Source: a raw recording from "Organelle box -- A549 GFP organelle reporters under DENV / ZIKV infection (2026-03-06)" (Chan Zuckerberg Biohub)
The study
Live human A549 lung adenocarcinoma cells, each well carrying one GFP-tagged organelle marker, were imaged every 6 h in two uninfected wells, a dengue-infected well and a Zika-infected well.

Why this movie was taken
It is one of nine Zika fields (well D5) with this marker, part of a systematic collection across markers and conditions; it was not chosen for any event. Left panel: GFP-tagged ATP1B3, a plasma membrane marker, as a maximum projection that may not span the cells' whole depth. Right panel: label-free phase of the same field, one plane, reconstructed from brightfield. Only 4 frames, at 0, 6, 12 and 18 h after the first frame; filming began a few hours after virus was added, exact delay and dose not given. 0.353 µm per pixel. No channel reports which cells are infected. Cells can move, divide or detach unseen between frames. GFP is shown with gamma 0.7 and fixed contrast, and the brightest parts can saturate; bleaching, drift and focus are uncorrected. Fields of one well may overlap and are not independent replicates.

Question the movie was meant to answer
In a well given Zika virus, do the distribution or brightness of ATP1B3-GFP, or the cells' shape, number and attachment, change over 18 h, and how does this compare with uninfected and dengue wells?

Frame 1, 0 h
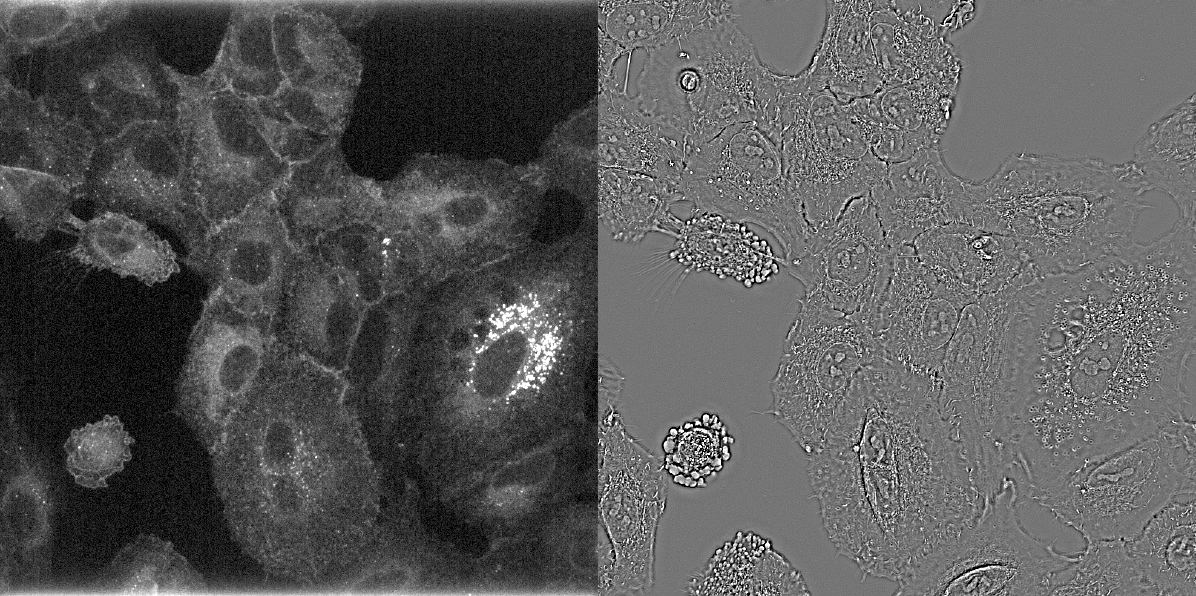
These A549 lung epithelial cells carry GFP on ATP1B3, a β subunit of the Na⁺/K⁺-ATPase. The β subunit pairs with the catalytic α subunit in the ER, and the pair travels through the Golgi to the plasma membrane, where it exports sodium and imports potassium, sustaining ion gradients and cell volume. Zika replicates on remodelled ER membranes, so infection could plausibly disturb pump delivery, turnover or cell survival; the experiment asks whether either the marker or the cells change.

Most cells are spread in a cohesive, incomplete sheet with cell-free gaps. ATP1B3 lines many cell–cell contacts, where two membranes meet edge-on, while the haze over cell bodies probably combines upper and lower membranes with protein in the secretory pathway, since it often brightens beside dark nuclei. One very large, flat cell holds dense bright puncta in a crescent along one side of its nucleus, probably endosomes or lysosomes holding tagged protein, though autofluorescent lysosomal residue would look similar. Two contracted cells beside the sheet are covered in blebs, one still tethered by thin retraction fibres, and a third, only partly in view, blebs over most of its visible surface. Stress, early death, incomplete spreading or, for the rounder one, division could explain this. Such cells can occur without virus, and nothing here identifies infection, so this is a mixed early baseline.

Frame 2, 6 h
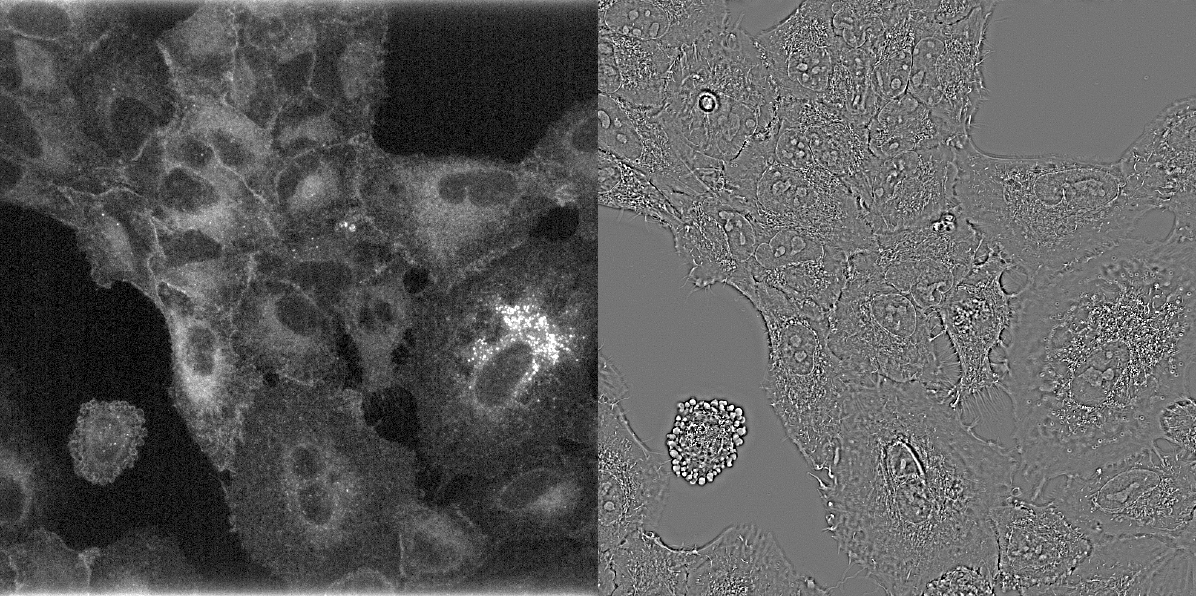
The sheet has remained alive and motile, with cells rearranging and packing more closely in its centre while ATP1B3 still outlines many contacts, so pump delivery to the surface shows no general failure. Cell bodies are slightly brighter, and perinuclear signal is stronger in several cells, notably one elongated along the free edge, perhaps from more pump in the secretory pathway or simply a thicker cell body.

Beside the large flat cell, a neighbour is probably in late mitosis. It has narrowed and trails retraction fibres across small new gaps, no nuclear outline or nucleoli remain, and ATP1B3 is excluded from two compact masses that are probably separating chromosomes. So at least some of the crowding can come from division, and the gaps here reflect mitotic contraction more than failing adhesion.

The tethered, blebbing cell is gone from its place, where spread cells now border the gap; it may have respread and joined them, or detached unseen. The partly visible blebbing cell has given way to smooth, spread cells. The rounder cell still blebs, but its footprint has grown by about 40%, from roughly 470 to 660 µm², which fits slow spreading better than a dying cell shrinking. The large cell's puncta remain on the same side of its nucleus, somewhat more tightly gathered. None of this is specific to Zika.

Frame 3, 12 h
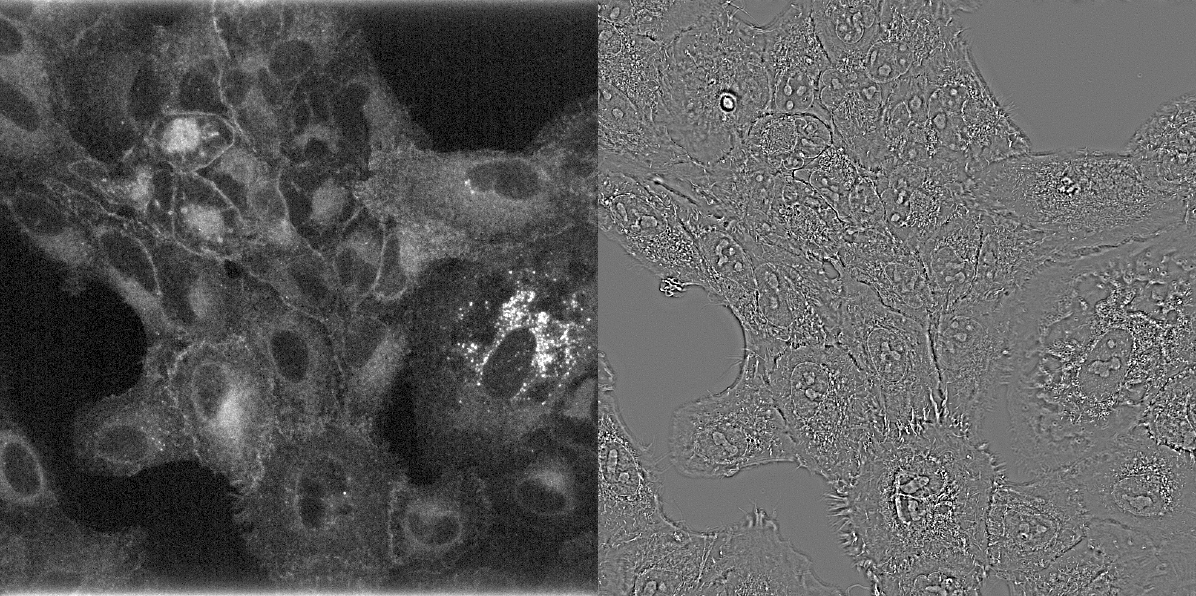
Several cells in the crowded centre have concentrated internal ATP1B3 into a compact mass beside the nucleus, while the rest of their cytoplasm is dimmer. A milder version was present in one cell at 6 h. In other cells, Zika and dengue draw ER membranes into compact replication compartments beside the nucleus, and the surrounding ER network thins (PMC10754076), so newly made pump in reorganised ER could produce this pattern. Golgi retention or thicker, crowded cell bodies could too, and infection is unmarked. Sharp ATP1B3 still outlines these cells' contacts, so the surface pool persists.

A well-spread cell joined to the sheet now occupies the rounder blebbing cell's place. It is probably the same cell, since that cell was already widening at 6 h, although replacement by a migrating neighbour is possible. Spread cells also fill the place of the probable dividing cell and have closed the small gaps on its flanks, as respreading daughters would, but their descent was not filmed. A cell-free opening of about 300 µm² remains along the edge of the large flat cell. That cell's puncta persist and are a little more dispersed, and the cytoplasm around its nucleus looks coarser. Below the sheet's centre, another broad cell has drawn in, leaving spiky retraction fibres, so adhesion is being remodelled rather than lost generally.

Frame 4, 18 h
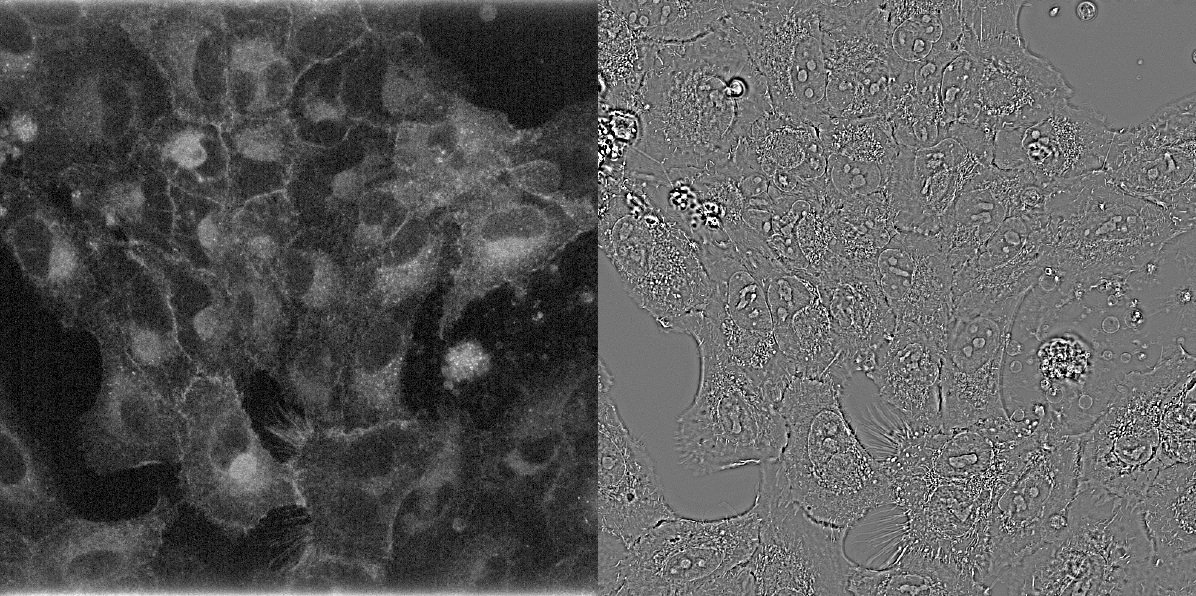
The large flat cell has almost certainly died: its spread body has collapsed into a compact, granular remnant holding dimmer ATP1B3 puncta, surrounded by small vesicles across its former footprint, now almost empty of GFP. Such fragmentation fits apoptosis or a lytic death, but six hours unseen hides the order of events. Fresh clusters of blebbed bodies carrying ATP1B3 lie on the sheet's left side, so more than one cell has probably been lost, though some may have drifted in.

Surviving cells are dimmer: their typical ATP1B3 signal has fallen about a fifth below its 12 h level, well away from the dead cell too. More of them now hold a compact, rounded ATP1B3 mass beside the nucleus, including cells along free edges, which weakens my crowding explanation. Less pump made, or more degraded, could lower the signal while what remains collects internally; flatter cells or focus could contribute. Reorganised ER, as Zika causes in other work, or Golgi retention remain possible. Contacts are still outlined, though more faintly, so a surface pool persists.

Below the sheet's centre, neighbours have pulled apart, leaving fans of retraction fibres across new gaps. Uninfected cells open similar gaps, notably around dividing cells, so these are not a sign of virus by themselves.

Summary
A549 cells assemble ATP1B3 with the Na⁺/K⁺-ATPase α subunit in the ER and send the pump through the Golgi to the plasma membrane, where it maintains ion gradients and cell volume. At 0 h ATP1B3 lined many contacts in an incomplete sheet. One very large, flat cell carried bright puncta along one side of its nucleus, and three cells at gaps in the sheet were blebbing. By 6 h the sheet's centre was more crowded, one cell was probably in late mitosis, the rounder blebbing cell had widened, and perinuclear signal had strengthened in some cells. By 12 h several central cells held ATP1B3 in a compact mass beside the nucleus, and a spread cell occupied the rounder blebbing cell's place. By 18 h more cells held such masses, including cells along free edges, while cells overall had dimmed. The large cell had collapsed into a granular remnant, blebbed bodies had appeared on the sheet's left, and neighbours below its centre had separated, leaving retraction fibres. ATP1B3 still outlined contacts throughout, so a surface pool persisted while internal protein was redistributed.

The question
Both distribution and brightness changed. Typical cell signal rose slightly to 6 h, then fell to about 18% below its starting level by 18 h. In three uninfected fields from two wells it rose steadily, by about 18–30%; a second Zika field and one dengue field rose to 6 h and then fell, as here. Bleaching alone would not explain that difference, although focus and cell thickness may contribute. Compact masses that stand out from the rest of the cell became more frequent here and in the second Zika field, less frequent in the uninfected fields, and rose only transiently in the dengue field. Uninfected cells also have perinuclear ATP1B3, so its presence alone means little.

Cells continued to fill gaps, from about 76% to 87% of the field, while uninfected fields went from about 67% to 85–94%, so there was no general detachment. One large cell almost certainly died between 12 and 18 h. In other work, Zika-infected A549 cells begin to round and lose adhesion at around 24 h (PMC9431523), so filming may have ended as damage began. The pattern is consistent with an effect of infection, but there is no infection marker, the fields are few, and each virus has one well.

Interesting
1. Compact internal ATP1B3 often sits against the nucleus, in places where the nucleus looks indented, and the rest of the cell dims. It could be pump retained in ER gathered by the virus, as Zika does in HeLa cells, where the ER clusters grow from about 16 h after infection (PMC10754076), or pump held in the Golgi. I am fairly sure of the pattern but unsure of the cause. Staining for Zika NS3 or double-stranded RNA with ER and Golgi markers would separate these; Endo H sensitivity would show whether the pump had left the ER.

2. The cell with by far the most bright puncta is the one seen to collapse. Heavy lysosomal load in an old or polyploid cell might make it vulnerable, but one cell may be coincidence. LAMP1 staining, untagged controls for autofluorescence, and caspase and membrane-integrity dyes would test this.

3. Blebbing is probably reversible: the rounder cell blebbed at 0 and 6 h while its footprint grew by about 40%, and a spread cell held its place at 12 h. Replacement by a neighbour remains possible. Imaging every few minutes with a death dye would decide.

